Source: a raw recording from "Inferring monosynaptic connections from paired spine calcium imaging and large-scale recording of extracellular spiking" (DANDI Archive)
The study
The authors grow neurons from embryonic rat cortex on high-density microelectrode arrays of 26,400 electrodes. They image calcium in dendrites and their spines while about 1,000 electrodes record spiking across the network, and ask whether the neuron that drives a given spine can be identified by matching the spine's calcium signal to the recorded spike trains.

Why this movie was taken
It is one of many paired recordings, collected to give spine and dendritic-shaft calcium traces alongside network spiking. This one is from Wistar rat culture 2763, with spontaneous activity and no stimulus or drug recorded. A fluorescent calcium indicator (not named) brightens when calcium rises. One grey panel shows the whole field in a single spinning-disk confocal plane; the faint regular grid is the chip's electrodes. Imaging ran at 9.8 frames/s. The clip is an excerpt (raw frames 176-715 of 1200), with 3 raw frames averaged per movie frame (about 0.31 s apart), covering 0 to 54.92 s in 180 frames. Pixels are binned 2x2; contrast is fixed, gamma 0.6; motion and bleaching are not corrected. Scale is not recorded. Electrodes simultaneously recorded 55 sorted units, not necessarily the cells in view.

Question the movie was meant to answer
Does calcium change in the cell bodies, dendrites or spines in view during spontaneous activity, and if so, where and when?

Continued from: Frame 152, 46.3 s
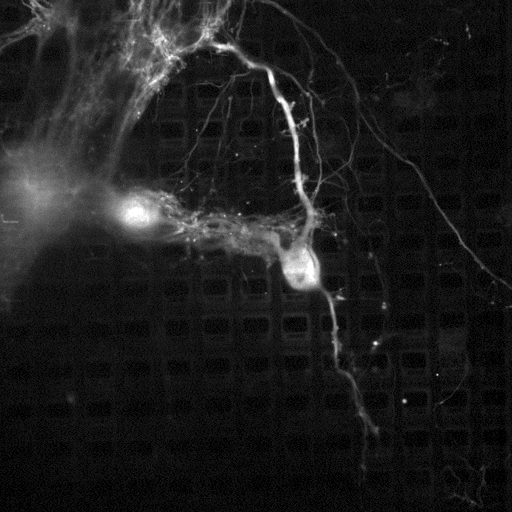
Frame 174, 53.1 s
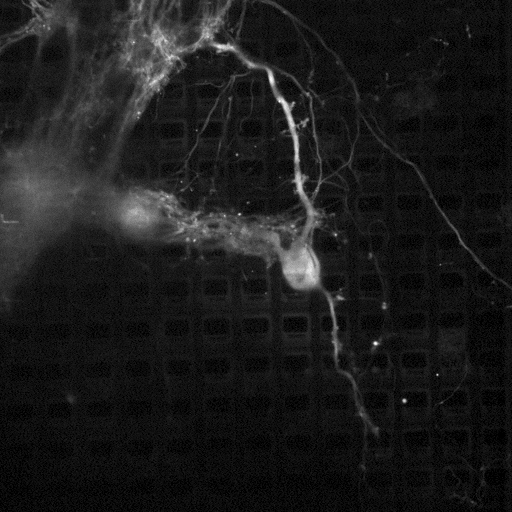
The strongest burst is over, and its neurons clear the calcium load. The second cell body, which had reached the display limit, dims fastest until about 47.6 s, then more slowly, and is nearly level by 50.9 s. The well-resolved soma decays alongside it with almost the same time constant, a little over 1 s, while its dendrite, the bundle and the distal arbor empty sooner. Larger compartments therefore recover more slowly here, but the second cell body is not unusual.

A small event interrupts the decay at 48.8 s. The strand below the tangle, the tangle and the distal arbor rise a little, and the well-resolved soma and dendrite by about 5 percent of a burst, while the bundle and second cell body hardly respond. The electrodes count 238 spikes near 48.6 s, as many as in a partial event, so most of the active cells lie outside this view or plane.

At the same moment two spots on the main dendrite, one at its spine cluster, and a protrusion beside the opposite process flash for about one frame, each far more than the nearby shaft. This is the clearest local signal on the main dendrite, as expected of synaptic input to spines, although boutons lying on the dendrite would look the same.

No third shared burst follows. The bundle's subgroup does not reliably stay excitable after shared bursts; synaptic depression or potassium currents may have silenced it.

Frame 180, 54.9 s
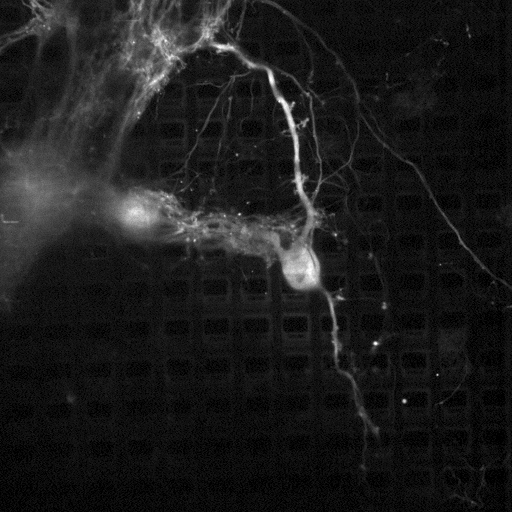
The subgroup fires first, and the whole network follows about 0.6 s later. By 53.4 s calcium has jumped in the bundle's fine neurites, the second cell body, the tangle and the strand below it, while the well-resolved neuron's dendrite and soma rise by only about an eighth of a shared-burst response. The protrusion on its opposite process again brightens much more than the adjacent shaft. The fibres are fading at 53.7 s. At 54.0 s calcium rises again there and now also strongly in the well-resolved neuron's soma, main dendrite and opposite process; the distal arbor responds only about half as much as usual.

This is the clearest case of a partial event leading into a shared burst. The subgroup may have supplied excitation that spread through recurrent synapses, but the earlier partial events that failed show it is not sufficient, and a separate trigger remains possible.

By 54.9 s neurites and dendrite have lost most of their rise, while both cell bodies stay raised. Within the shared burst, spines rise and fade with their shaft, so isolated synaptic input is hidden; the clip ends too soon to show whether a second burst follows.

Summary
These cortical neurons alternate between shared bursts that recruit everything in view and smaller events that recruit only some of them, with intermediate cases between. Spiking probably opens voltage-gated channels that raise calcium, and extrusion and buffering then lower it. Shared bursts raised calcium in the well-resolved neuron's soma and dendrite, the second cell body, the neurite bundle and distal, probably axonal fibres at 0.6 s, from 2.8 to 3.7 s, and at 25.5, 28.8, 43.6, 45.7 and 54.0 s. Partial events at 4.3, 9.2, 15.0, 30.7, 32.2, 35.3, 38.5 and 53.4 s lit the bundle, tangle and, to varying degrees, the second cell body, while the well-resolved neuron responded little, at most about a quarter of a burst. At 37.7 s it joined at about half size. Near 20.9 s it fired strongly while the second cell body responded weakly. Small events at 12.9, 17.2 and 48.8 s barely involved this field although the electrodes registered firing. The 53.4 s event preceded a shared burst by about 0.6 s.

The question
Yes: calcium changes in cell bodies, dendrites, thin neurites and probably spines. The well-resolved neuron and second cell body are both brighter at 26.1 s, during a shared burst, than at 14.7 or 37.4 s, between events. In shared bursts spines rise with their shaft, so local input is hidden. Outside them a few small spots brighten while the shaft beside them changes little: a protrusion on the opposite process at 9.2, 32.2, 35.3 and 53.4 s, and two spots on the main dendrite at 48.8 s. These may be spines receiving input or axonal boutons lying against the cell; one plane cannot tell. Without matching each spot to sorted spike trains, presynaptic partners cannot be identified.

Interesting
First, shared bursts recurred within 2 to 3 s on three occasions, separated by long gaps. In other cortical cultures network spikes also come in series, attributed to facilitation opposed by synaptic depression and slower adaptation (PMC3795681). Pairing is not a fixed rule: in another recording of this field (rec_15975306) broad events come about 3 to 9 s apart. Long array recordings could test its regularity.

Second, a subgroup repeatedly fired with little response in the well-resolved neuron, yet one event involved it at half size and one preceded a shared burst. It could be a weakly coupled assembly that sometimes ignites the network. The separation is graded, and causation is not shown. Sorted spikes could test the order, and selective optogenetic stimulation or silencing could test causation.

Third, local spots recur with the subgroup's firing while the postsynaptic shaft stays level. If they are spines, their timing against single sorted units could name the presynaptic neuron; imaging at higher resolution or blocking NMDA receptors would separate spines from boutons. Both cell bodies, by contrast, clear calcium with similar time constants near 1.0 to 1.3 s, slower than thin neurites, so compartment size and indicator kinetics suffice to explain their slow tails.

